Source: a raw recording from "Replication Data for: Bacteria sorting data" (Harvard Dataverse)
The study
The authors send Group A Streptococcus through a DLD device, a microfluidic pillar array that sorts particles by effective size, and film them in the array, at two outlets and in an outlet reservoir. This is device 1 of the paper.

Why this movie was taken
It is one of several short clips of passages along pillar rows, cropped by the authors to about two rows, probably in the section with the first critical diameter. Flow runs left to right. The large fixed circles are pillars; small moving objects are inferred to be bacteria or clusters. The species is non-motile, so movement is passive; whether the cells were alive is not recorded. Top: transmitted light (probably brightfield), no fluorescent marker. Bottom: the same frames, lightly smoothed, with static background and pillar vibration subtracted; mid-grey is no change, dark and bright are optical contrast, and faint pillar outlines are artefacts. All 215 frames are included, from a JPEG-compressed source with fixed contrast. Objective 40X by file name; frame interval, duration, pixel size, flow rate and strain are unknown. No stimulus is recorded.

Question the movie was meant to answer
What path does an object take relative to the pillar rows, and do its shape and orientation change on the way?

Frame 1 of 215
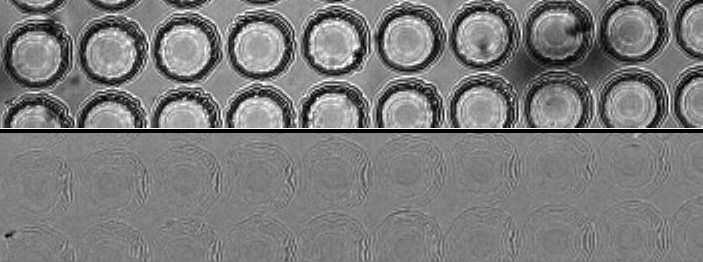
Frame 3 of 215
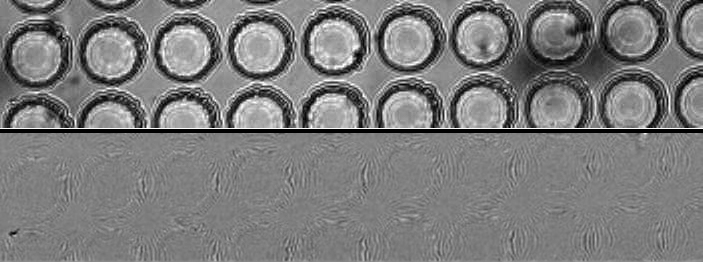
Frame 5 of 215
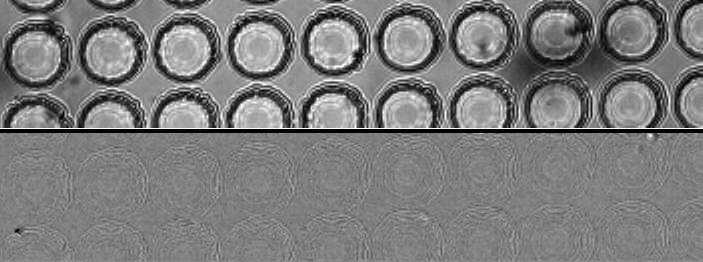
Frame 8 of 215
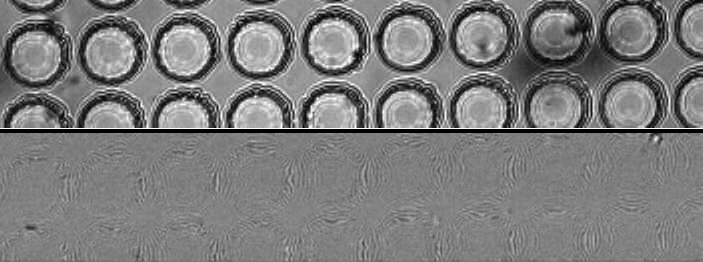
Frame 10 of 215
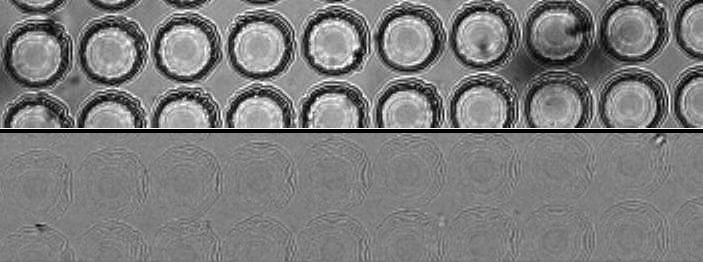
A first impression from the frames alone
No object is seen to cross a gap, whatever its contrast or distance from the row. Seen: the leader passes nine gaps, the follower about eight and the slower faint object at least gaps four to six. The upper-lane object passes one. No lane change is seen. Established: objects below the critical size should cross about once per repeat, estimated here as 24 pillars from the row tilt. Inference: the pooled passages are comparable to one full repeat, so at least one crossing might be expected if some objects were small. Either all exceed the critical size, or the local flow is parallel to the row rather than horizontal in the image. The second option would weaken the bump reading of the leader, because any tracer would then appear to stay in lane.

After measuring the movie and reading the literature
Visible bacteria all ride one pillar row
In four clips chosen by the authors as 'displaced', no bacterium or cluster visible enough to track was seen dropping through a gap between pillars, as expected for objects above the sorter's size cut-off; fainter objects could not have been seen, and the flow direction was not measured.

A deterministic lateral displacement array separates objects by whether they can follow the fluid through the gaps of a tilted pillar row. Small ones slip through periodically; large ones are pushed back by each pillar and ride the row. The first reader saw no crossing and asked whether every object is large or whether the flow runs along the row.

The deciding test, tracer beads or a channel wall to give the flow direction, cannot be run here. The clips were also chosen by the authors as 'displaced', so there is no negative control.

What is seen: no crossing in 128 gap passages, linked into 32 track pieces in four movies, and nothing deep in a gap. Injected specks were recovered in every gap at contrast 25 but almost never at 15 or below. The claim therefore covers visible objects only, not faint single cocci. Ten of the 32 pieces are lost before the edge or the end of the movie, so they cannot each be certified.

The first reader's count, pooled against one crossing per 24 pillars, is not the best test. In modelled Stokes flow normal to the pillar columns, a point tracer this close to the row sinks 1-3 px per gap, crossing after 2-4 gaps from -25 px and 5-7 from -30 px. One track in another movie passes nine gaps at about -25 px with a drift of 0.20±0.12 px per gap, and the median over 15 long pieces is 0.2. Bumping explains this. All but two passages lie in a narrow band above a row and none in mid-lane, where injected specks were detected as well.

Some measurements go the other way. Three of the 15 long pieces sink measurably, at 0.4-0.6 px per gap, though more slowly than a model tracer. The fore-aft asymmetry of the paths fits flow parallel to the row at least as well, although a bumped object would also return to its starting offset. Flow parallel to the row would hold any tracer in lane. I disfavour it because the columns are vertical while the rows tilt 2.4 degrees, marking a sheared lattice with probably horizontal flow (inference), and because unfocused tracers would fill the lane. Upstream focusing followed by row-parallel flow remains possible.

One object in another movie dips halfway into a gap, lingers and climbs out; it is a single event with no tested cause.

The source paper was not found. Bump mode, and bacteria all displaced when the cut-off is small, are already in print. This is a check of the device working as intended, not a new finding.

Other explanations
1. Local flow parallel to the rows: about 15%, untested directly. It predicts constant offset, and the observed asymmetry, about -1 to -1.5 px, falls within its -0.8 to -1.6 px, whereas a tracer in column-normal flow gives about 0 to -1.0; a bumped particle must also return to its offset, so this does not decide. Against it: column orientation and the empty mid-lane. Upstream focusing followed by row-parallel flow is not excluded.
2. Detection and selection bias: certainly limits the claim. Objects below contrast of about 20 are invisible in gaps, and the clips were chosen as displaced. It does not explain the constant offset of the long tracks.
3. Adhesion or sliding holding small objects on the row: about 5%. Paths repeat smoothly at each pillar, with no arrest seen beyond the slow dip in other4.
4. A crossing hidden by track loss or identity swap: about 5% that at least one visible object did so. 10 of 32 pieces are lost, but no event lies deep in a gap.

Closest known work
Nearest opened: PMC7823954 (passages read). E. coli in DLD; small particles zigzag and large ones are displaced. Its sorting device #1 has period 23 and 2.49 degrees, close to the tilt here, and in its device #2 (Dc 0.64 um) all cells were in displacement mode. Same: bacteria all displaced when Dc is small. Different: species; I saw no per-gap tracks in the passages read. Left as new: only per-gap offsets for streptococcal objects in these clips, a routine measurement.
PMC13118485 (passages read): Lund group; routing of microspheres and clusters in an N=60 rotated square array. It says rhombic arrays suit multi-section devices and that their anisotropic permeability broadens the zigzag-displacement transition. It cites 'Size-based sorting of dynamic bacterial clusters' (Lab Chip 2026), not opened. Different: outlet statistics.
PMC8951003 (passages read): bacteria and minicells; bump mode keeps a particle out of the first streamline in every row. Same mechanism; outlet counts.
PMC6630740 (search opening only): simulated red blood cells in displacement and zigzag modes.

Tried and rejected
Fore-aft asymmetry as a test of flow direction: not discriminating. First flow solutions for radii 27 and 30 px diverged; replaced by superposing two driven solutions. Some tracers stalled numerically and gave no crossing time. A streak suspected far from the row in other3 showed no clear object. A check returned no output and was rerun as a check. Shallow events at -14 to -16 px lie at the zone's upper edge and are dips.
Processing as a cause: the panel has static background and vibration subtracted, and I removed six further vibration components, so a stationary or very faint object in a gap could be erased. Moving specks injected into the supplied panel survive my steps at contrast 25; the authors' or dataset's earlier subtraction could not be tested. Kymographs take a maximum across a band, so identities where tracks overlap are uncertain. The crop cuts the lower gaps in main and other2, and other3 has every second frame. None of these would create a constant offset.

